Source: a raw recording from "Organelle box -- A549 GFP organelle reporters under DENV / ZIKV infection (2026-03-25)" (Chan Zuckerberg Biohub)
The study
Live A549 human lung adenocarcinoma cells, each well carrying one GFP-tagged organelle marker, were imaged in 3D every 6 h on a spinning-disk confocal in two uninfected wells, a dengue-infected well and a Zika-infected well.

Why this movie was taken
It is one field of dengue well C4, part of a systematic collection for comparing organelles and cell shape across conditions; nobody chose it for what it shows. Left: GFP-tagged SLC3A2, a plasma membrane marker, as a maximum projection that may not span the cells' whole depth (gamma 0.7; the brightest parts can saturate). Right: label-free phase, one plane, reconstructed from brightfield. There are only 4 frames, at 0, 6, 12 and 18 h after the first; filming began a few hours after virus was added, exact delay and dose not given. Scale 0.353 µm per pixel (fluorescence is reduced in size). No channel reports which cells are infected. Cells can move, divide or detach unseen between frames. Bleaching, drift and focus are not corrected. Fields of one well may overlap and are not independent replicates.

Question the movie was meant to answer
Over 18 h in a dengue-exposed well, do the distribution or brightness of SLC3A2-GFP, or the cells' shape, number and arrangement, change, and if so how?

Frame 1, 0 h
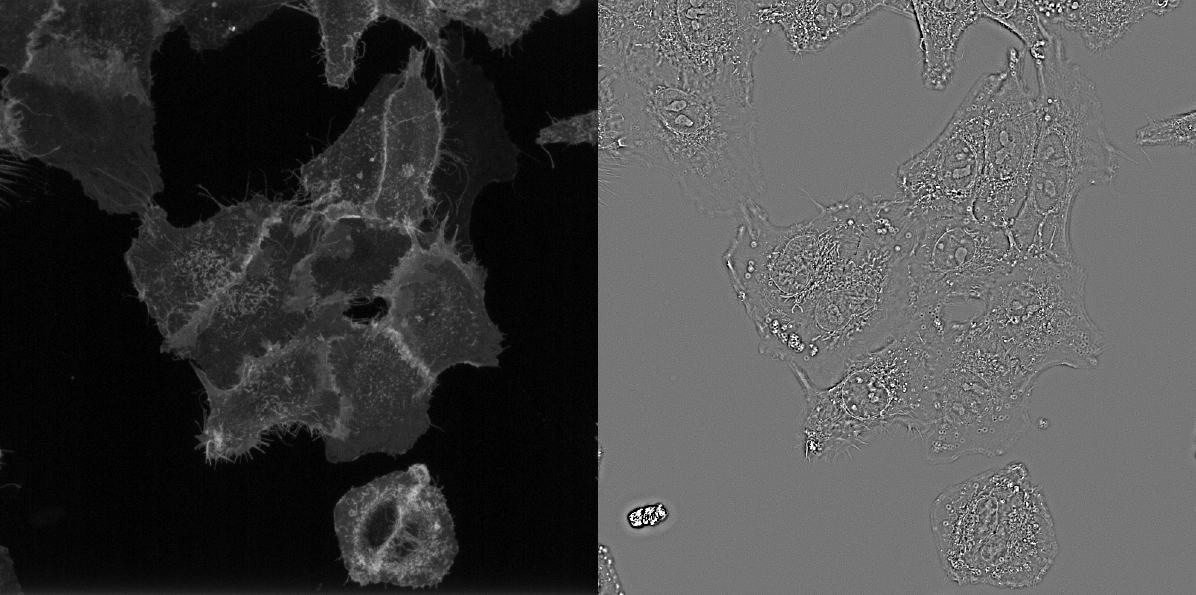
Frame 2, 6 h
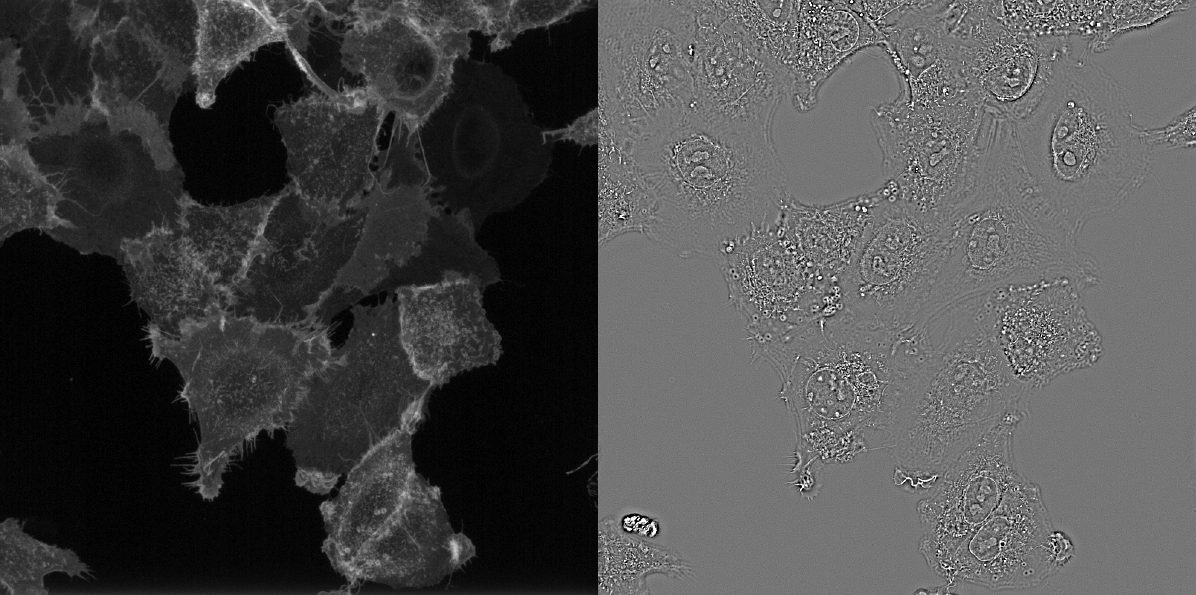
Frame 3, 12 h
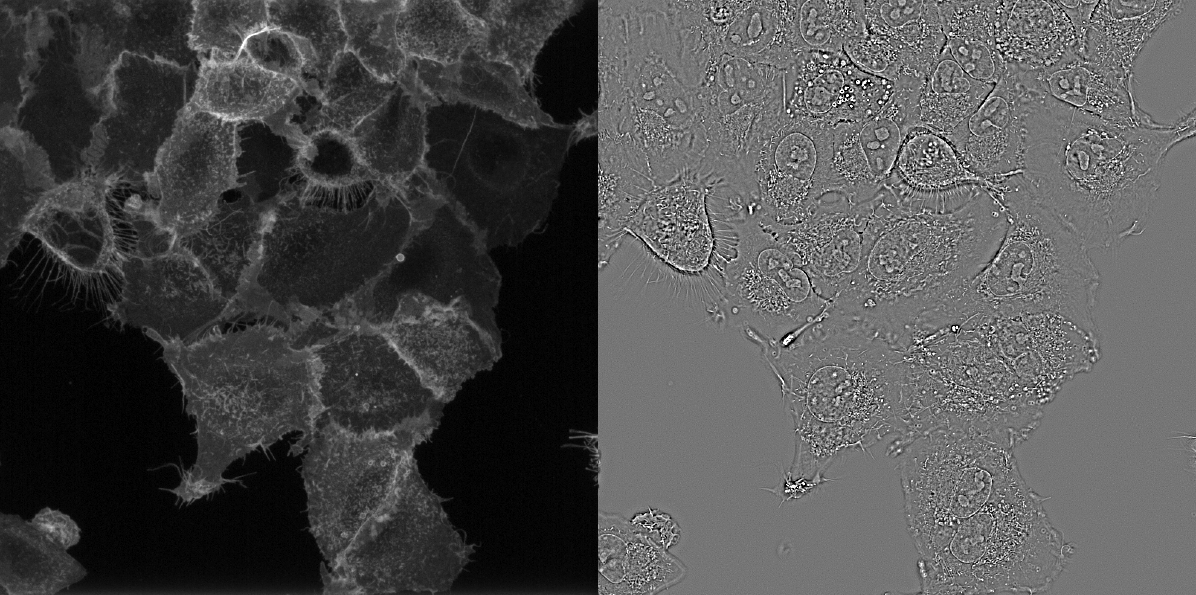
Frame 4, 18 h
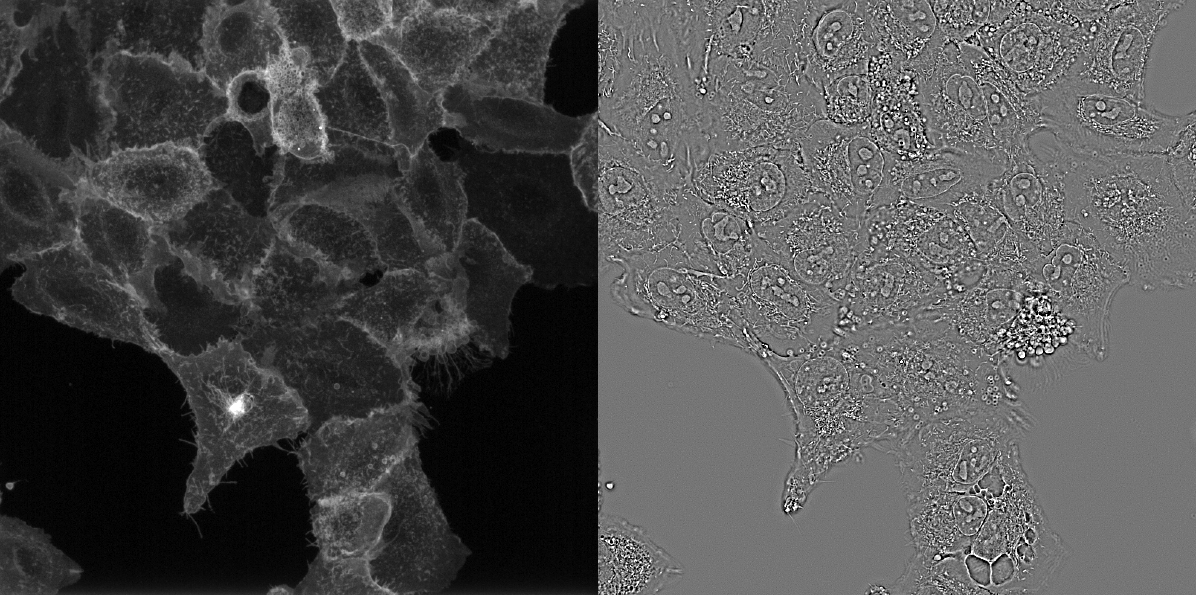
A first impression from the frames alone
Large thin-walled clear compartments appear between 12 and 18 h, packed like foam. Seen: at 12 h the lower cells are flat with ordinary granular cytoplasm. At 18 h several large clear compartments abut along thin walls that meet in Y-shaped junctions, and the wall between the two largest has no SLC3A2 rim. Inference: walls without the plasma membrane marker slightly favour swollen internal vacuoles (endosomal, macropinocytic or ER-derived) over fluid trapped between cells. Other work describes ER-derived vacuoles in Zika infection. The notes record similar compartments in a Zika field and possibly another dengue field, and none in three uninfected fields, which is too few to call them viral. The onset within one interval in an otherwise healthy-looking sheet is the most notable change here.

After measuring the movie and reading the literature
Large internal bubbles appear in dengue-well cell
In a dengue-exposed well, one lung cancer cell was seen with large, thin-walled, clear compartments at 18 hours that were not there at 12 hours, and the wall shared by the two largest carries no visible surface-membrane marker, so they are probably swollen internal compartments, though whether the virus caused them is untested.

First, what could not be tested: infection of the cell, the identity of the compartments, SLC3A2 on the walls at the other two foam sites, and continuity through depth. The claims below are limited accordingly.

Seen: at 18 h, one flat SLC3A2-dim cell at the bottom of the sheet holds two large compartments sharing a straight septum, a third large one and a row of smaller ones. At 0, 6 and 12 h the same place has ordinary granular cytoplasm. One compartment was measured at about 9 µm. Onset is bracketed by a 6 h gap, and following the same cell is an inference from position and dim GFP.

In that cell, 3 of 7 wall profiles are free of SLC3A2: the septum (41.7, lumens 41.6 and 40.3) and both roofs, against about 101 at a nearby junction. A wall of two plasma membranes should have brightened. Two other walls touch a neighbour's bright border and cannot be read, and two more show weak rises (about 42 to 61 and 60 to 75), which speak mildly against. I therefore put an intracellular origin at about 75%. The organelle is untested.

Could the processing have made it? Not the compartments: they are sharp, matched to one cell and absent earlier. The missing rim could be affected: the GFP is a maximum projection that may not span the cell, is reduced in size and gamma-adjusted, so bright sheets above or below could mask a thin wall, while the phase is one plane.

Repeats: foam-like phase texture is present in 3 of 3 infected fields and 0 of 3 uninfected ones, always at 18 h. With labels hidden, 10 of 52 infected-well tiles were foam-like and 0 of 20 uninfected. These ten are only three sites in two wells, sampling was uneven and I had seen the fields. At the ZIKV_7 site a bright SLC3A2 contour follows the outline, so it may be trapped fluid. An uninfected cell has smaller round vacuoles, some SLC3A2-positive; my discs there were placed on bright GFP, so that control is biased. A viral cause stands at 35-40%.

The record reports nothing of this. The nearest paper opened, PMC6971992, reviews ER-derived vacuoles in Zika infection; dengue vacuolates monocytes, and mock ones too; A549 vacuolates under a drug. What is left as new is one case of SLC3A2-free walls in one dengue-well A549 cell. Next: blind counts over all 35 fields with this marker, then viral antigen, ER and LAMP1 stains, a fluid tracer and full-depth stacks.

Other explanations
1. Fluid between stacked or abutting cells, or blisters under the cell: about 20% here, higher for ZIKV_7. For: clear crescents beside a mitotic cell in uninfected1_6 f4 and around a cell in ZIKV_7 f4 look like films or clefts; in the ZIKV_7 foam site a bright SLC3A2 contour follows the outline; a compact cell lies next to the vacuolated one; weak GFP rises on two outer walls. Against: the septum does not brighten (42 against 101 at the junction).
2. Macropinosomes or endolysosomes: as likely as ER. For: A549 makes macropinocytic vacuoles under Jaspine B (PMC9267113); an uninfected cell has vacuoles. Against: some of those carry SLC3A2, though membrane may be diluted on swelling.
3. Degeneration or crowding unrelated to virus: about 50% or more as the cause. For: one cell; a blebbed body is present at 18 h; sheets are denser by then. Against: no foam in 3 uninfected fields.
4. Focus or phase-reconstruction artefact: under 3%; sharp walls and cell-matched location.
5. Open holes in the sheet: excluded for the pair; lumens read GFP 40-42, medium 5.

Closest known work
Nearest opened: PMC6971992 (opened), a review of ER-derived vacuoles and paraptosis-like death in Zika-infected cells, by time-lapse and EM. Same: large cytoplasmic vacuoles in a flavivirus setting. Differs: Zika, infection verified, organelle identified. Left as new: only the single case of SLC3A2-free septum and roofs in one cell of a dengue-exposed A549 well.
PMC9555206 (opened): Zika in neural progenitors, 217 of 247 infected cells vacuolated; different cell and virus, far more frequent.
PMC7508361 (opened): Zika in human myoblasts, vacuolation at 48 h; different cell and virus.
PMC8121593 (opened): dengue coculture vacuolates blood monocytes, 82.5% against 24.1% in mock at 24 h; same virus, different cell, and mock cells vacuolate too.
PMC9267113 (opened): drug-induced macropinocytic vacuoles in A549; same line, no virus.
PMC7290589 (opened): Zika in A549; passages found report no vacuoles.
PMC5470047, Monel et al. 2017 (not readable): the primary Zika paper, known only through the citations above.

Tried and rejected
First detector returned zero everywhere, including the visible vacuoles; discarded. A ray-casting detector found them but also flagged nuclei and mitotic cells in every condition; its counts are not evidence. A contrast-ranked version gave 192 candidates; the top 72 were shuffled and scored without labels. Tiles per movie were uneven: ZIKV_7 29, uninfected1_6 16, DENV_5 13, DENV_2 10, uninfected2_4 3, uninfected1_3 1, so whole frames of all movies were also inspected by eye. Round dark vacuoles scored in the same way were not infection-specific: 6 in ZIKV_7 at earlier frames or edge, 3 in uninfected2_4, 1 in uninfected1_6 and others. Area fill failed for four of five compartments. Folder other2 was in the sandbox but not viewable and not used. The tenth search was the last allowed; one for dengue ER dilation was refused. Wall profiles in DENV_5 and ZIKV_7, and a cell count per field, were wanted but the call allowance was spent.

